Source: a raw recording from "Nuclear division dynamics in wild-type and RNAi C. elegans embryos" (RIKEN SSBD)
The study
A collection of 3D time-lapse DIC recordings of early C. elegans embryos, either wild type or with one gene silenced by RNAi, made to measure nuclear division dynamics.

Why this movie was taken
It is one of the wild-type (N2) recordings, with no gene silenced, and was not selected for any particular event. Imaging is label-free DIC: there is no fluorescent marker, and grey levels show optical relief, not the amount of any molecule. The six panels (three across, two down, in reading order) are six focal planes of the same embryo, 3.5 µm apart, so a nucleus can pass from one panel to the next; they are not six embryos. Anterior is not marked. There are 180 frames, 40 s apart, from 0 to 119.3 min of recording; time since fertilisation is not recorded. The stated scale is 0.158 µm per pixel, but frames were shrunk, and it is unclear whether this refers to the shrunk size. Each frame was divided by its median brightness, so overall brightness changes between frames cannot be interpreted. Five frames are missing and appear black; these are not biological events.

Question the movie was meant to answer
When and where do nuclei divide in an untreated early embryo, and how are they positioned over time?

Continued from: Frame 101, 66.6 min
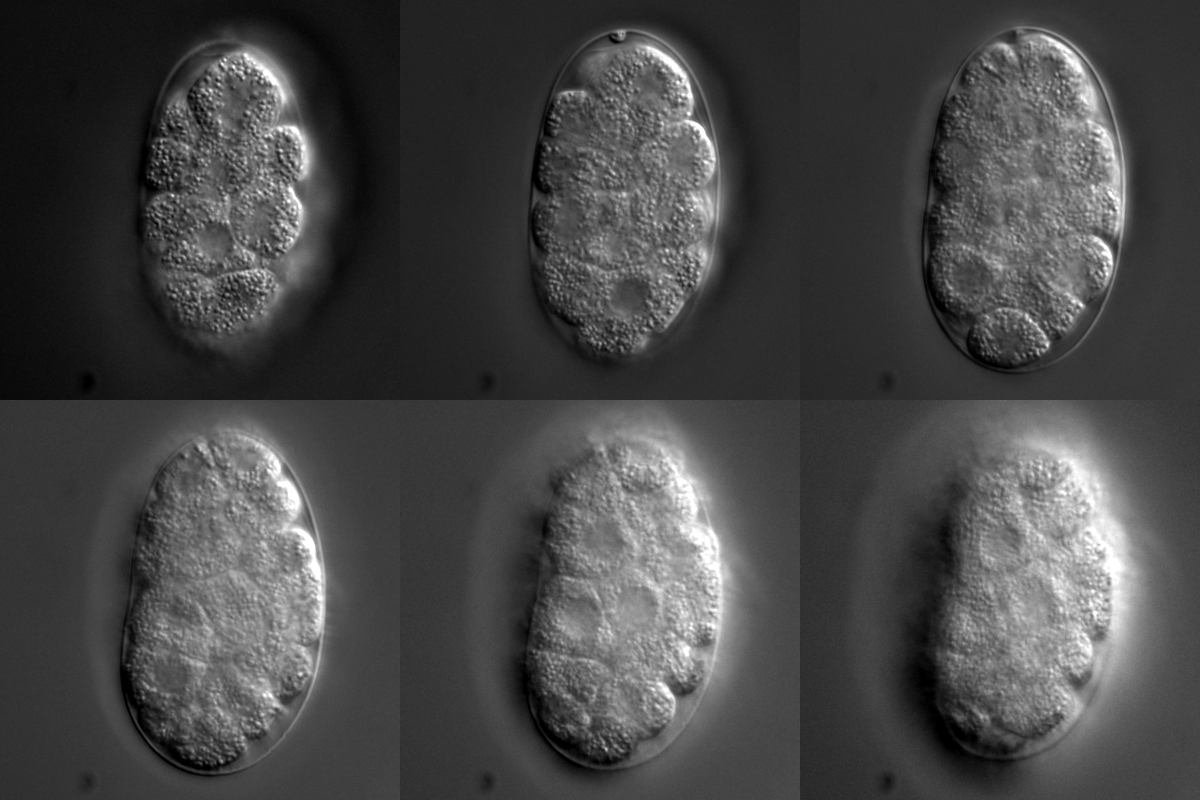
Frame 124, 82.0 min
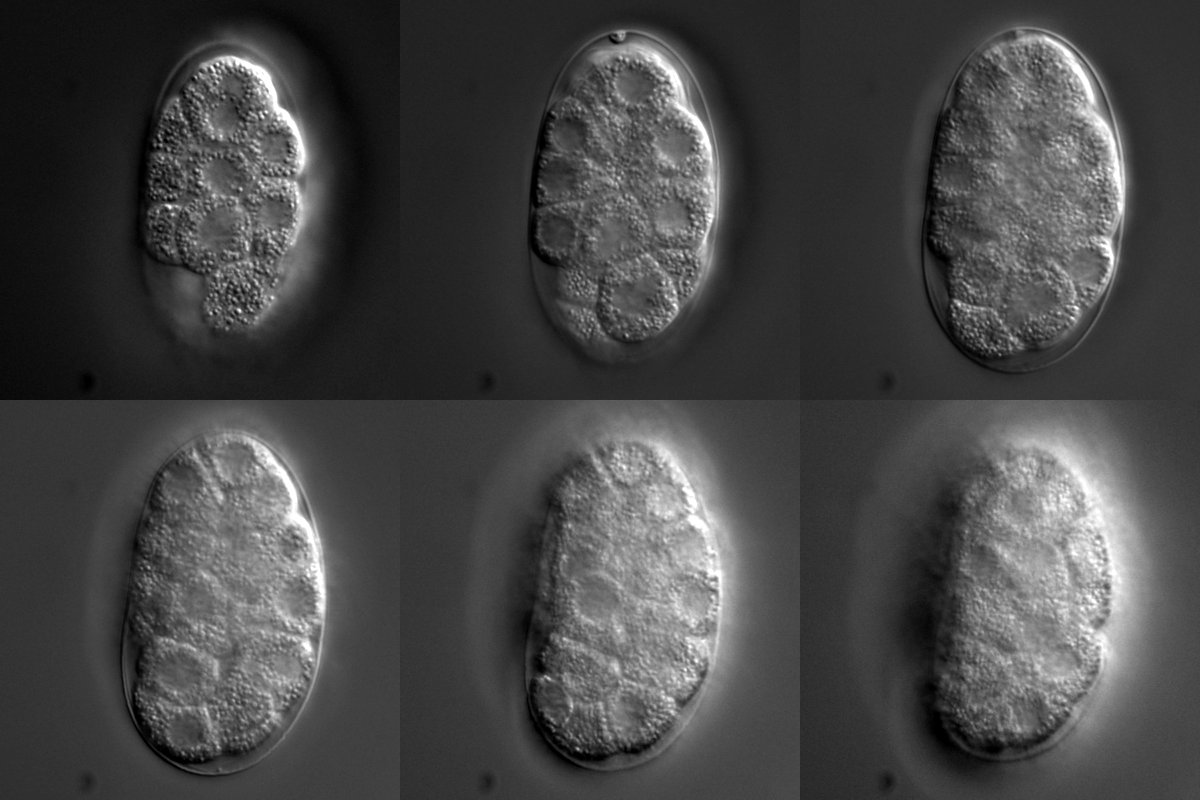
The embryo has passed through the AB division into interphase, and the germline has probably made its last early unequal division, giving about 24–26 cells by lineage rather than by direct count. AB nuclei reformed by about 69–72 min, then enlarged; they remain round at 82.0 min, so the next AB mitosis has not clearly begun.

P3 widened at the posterior pole by 69.3 min. By 72.0 min a small, sharply edged cell lay deeper there, and nuclei followed in the posterior cells, consistent with P4 and D, though I cannot assign each one. A deep nucleus gave way to a new boundary by about 76.6 min, perhaps an MS daughter dividing.

Two neighbouring cells whose nuclei trace back to C's division rounded up from about 79 min, the larger, posterior one most clearly, suggesting that both C daughters approach mitosis. A gap beside them opened steadily from 74.6 min.

Two ventral nuclei traceable to E's division stayed round through the AB wave and have drifted slightly inward. In other work Ea and Ep have extended cycles and ingress from the 26-cell stage (PMC4152275); the drift could be the start of this, but their outer surfaces are not resolved.

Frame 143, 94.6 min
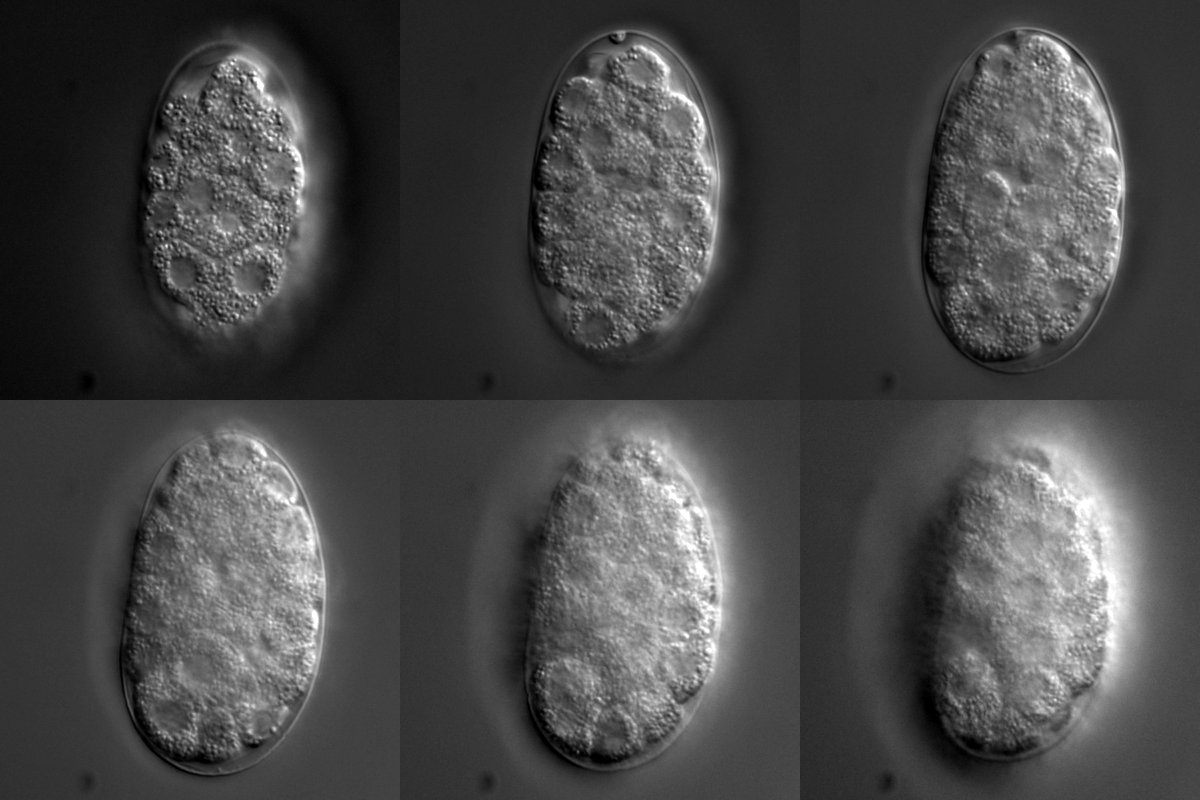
The AB lineage has gone through another near-synchronous mitosis, taking 16 cells toward 32, after the two probable C daughters had divided ahead of it. The larger one split between 82.0 and 86.0 min, and two neighbouring cells filled most of the gap in the shallowest plane, both with nuclei by 88.0 min. The nucleus of its anterior neighbour faded near 84 min and a small one reformed there by about 86 min.

Most AB nuclei stayed round to about 89 min and lost contrast between 89 and 92 min. Their cells then reshaped, and by 92.6–94.6 min more numerous, smaller lobes scalloped the embryo's edge and smaller nuclei were reforming. By lineage this suggests roughly 44 cells, not a direct count.

A large round nucleus traceable to E's posterior daughter persisted through the AB wave and moved inward. Between about 83 and 93 min its distance from the ventral edge grew from roughly 9 to 14 µm, if the stated scale applies, with smaller nuclei lying between it and the shell by 90 min. This fits the ingression of Ep, which with Ea opens gastrulation (PMC3583717). A deep posterior cell also became sharply rounded from 90.6 min around a large nucleus, perhaps preparing for mitosis.

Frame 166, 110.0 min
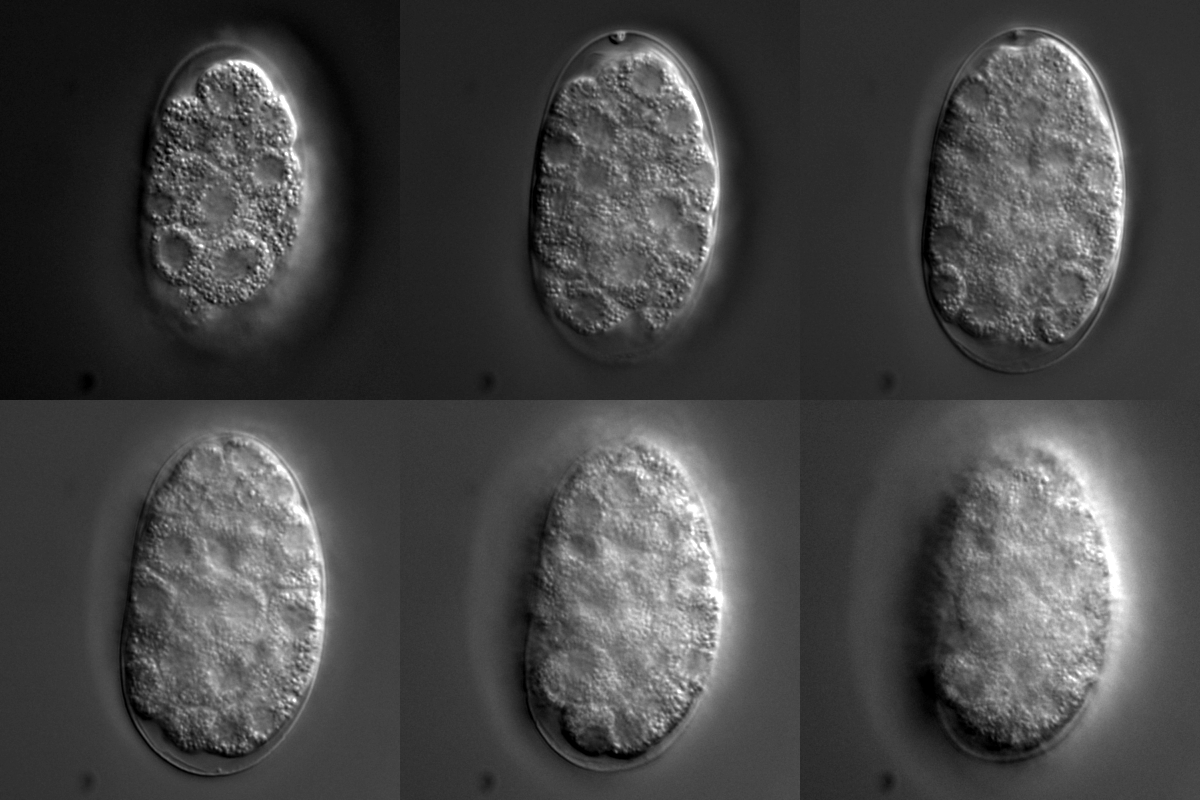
The AB lineage has spent most of this interval in interphase, while posterior cells continue on separate, slower timetables. AB nuclei were small and newly formed at first, became clear by 97–100 min, then enlarged; most remain round at 110.0 min, so the next AB wave has not clearly begun. Their cells have flattened together again, smoothing the scalloped outline.

The large inward nucleus traced to E's posterior daughter disappeared at about 96 min, probably envelope breakdown. That is about 40 min after E divided, matching the 40–42 min cycle reported for Ea and Ep, against 22–24 min for MS's daughters (PMC4152275). Its daughters are not resolved here.

Two neighbouring posterior cells in the shallowest plane, traceable to the probable C-derived pair, are now sharply rounded around large nuclei, suggesting approaching mitosis. The rounded cell at the posterior pole kept its nucleus, so the notch beside it by 107–110 min probably marks a neighbour rather than its own division. A deeper posterior nucleus faded at about 103–105 min as the deep rounded cell lost its crisp outline, consistent with a division, perhaps of D.

The cell mass has drawn away from the posterior shell, and a mid-depth cleft has faded, suggesting tighter packing.

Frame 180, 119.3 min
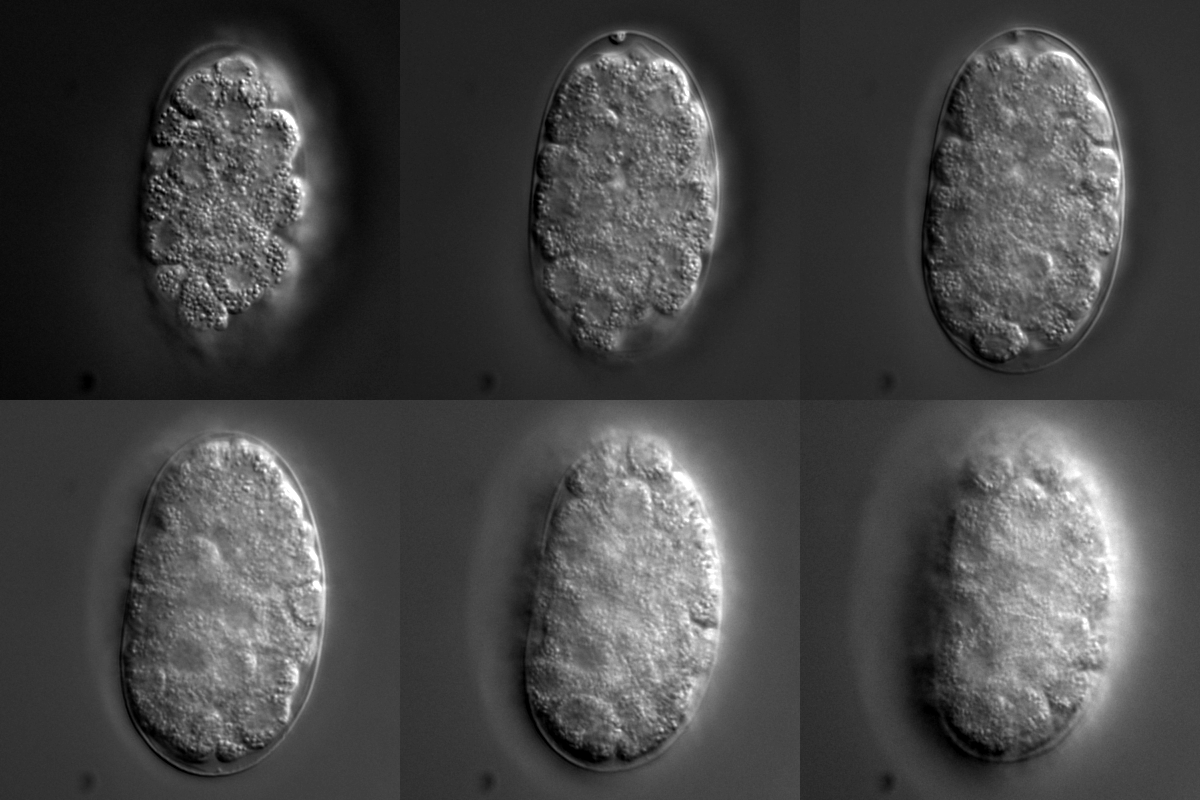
The AB lineage has entered another near-synchronous mitosis, taking 32 cells toward 64, and the recording ends before it finishes. AB nuclei mostly stayed round through 116.0 min and had largely lost their rims by 118.0 min, suggesting envelope breakdown. By 119.3 min rounded lobes and notches scallop both flanks and the anterior end, as expected when stiffened cells elongate and furrow; not every separation is resolved.

The rounded posterior pair, possibly C-derived, went first: one cell lost its large nucleus and reshaped by about 114 min, the other by about 116 min. Smaller lobes replaced them, supporting division, and one sharply bounded cell now protrudes into the posterior space. The nucleus of the rounded pole cell also faded by about 116.6 min.

A few smooth areas persist at mid-depth toward the posterior, probably nuclei on slower timetables. AB envelope breakdowns, near 46, 65, 90 and 117 min, give cycles of roughly 19, 25 and 27 min. In other work, cycle time lengthens as AB cells shrink (PMC4309120). Replication initiation factors have been implicated in the AB–P1 delay, but their role in later cycles is untested there, so their dwindling is only a guess.

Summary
The embryo divides a fixed volume of maternal cytoplasm inside its eggshell, with no evident growth. Polarity, spindle pulling and cell contacts set division timing and place. The zygote, with its pronuclei probably met at 0 min, lost its nuclear outlines by 2.7 min and had cleaved into larger AB and smaller P1 by 7.3 min. AB divided from about 18 min and P1 from about 21 min, giving four cells by 22 min. ABa and ABp divided largely in depth around 32–36 min, EMS around 37–38 min and P2 around 40 min, giving eight cells.

The AB cells then divided in near-synchronous waves, with envelope breakdown near 46, 65, 90 and 117 min, while other lineages kept separate timetables. MS and E divided around 54–57 min, C around 59–61 min, P3 probably around 65–72 min and the C daughters probably around 83–86 min. A nucleus traced to E's posterior daughter stayed intact until about 96 min and moved inward, consistent with ingression. Cells rounded and furrowed in mitosis, then flattened together in interphase. The last AB wave, toward 64 cells, was unfinished at 119.3 min.

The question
The movie answers this partly: clearly to eight cells, well for AB timing afterward, and poorly for most individual late nuclei. The pronuclei lie near mid-length at 0 min, and four nuclei at 27.3 min occupy ABa, ABp, EMS and P2, P2's being smaller, deeper and posterior. At 40.0 min AB nuclei sit at different depths while P2 divides. At 61.3 min round AB nuclei coexist with newly divided C. Nuclei often shifted before mitosis: AB's moved to mid-cell by 15.3 min, P1's moved forward, and the nucleus of E's posterior daughter moved from about 9 to 14 µm off the ventral edge between 83 and 93 min, if the stated scale applies. At 119.3 min crowding and blurred deep planes prevent a full count. Lineage names beyond about 12 cells are mostly inferred; the C and E daughters can be traced back to their mothers' divisions.

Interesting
1. The cell mass shifted as a unit around 40.7–42 min, as P2 finished dividing. This could be a roll driven by cell shape changes within the shell, or by chiral cortical flow. I am fairly confident of coordinated motion, but not its cause. Tracking labelled nuclei and polar bodies, in altered shell shapes and after cortical-flow perturbation, would test this.

2. AB cycles lengthened, at roughly 19, 25 and 27 min, while E's posterior daughter took about 40 min. The AB trend could reflect shrinking cell volume (PMC4309120) or, more speculatively, dwindling replication factors; the E lineage's long cycle depends on WEE-1.1 (PMC4152275). The trend is convincing, though each breakdown time carries a minute or two of uncertainty. Altering embryo size or ploidy and timing S phase with fluorescent PCNA would help separate causes.

3. The ABa and ABp divisions skewed in concert at about 34 min, the shallow daughters lying anterior. This could be the first left–right asymmetry. I am moderately confident of the skew, less so of handedness, because image orientation is uncertain. Calibrated imaging with labelled myosin and spindles could show whether chiral flow precedes it, and inhibiting flow could test causation.

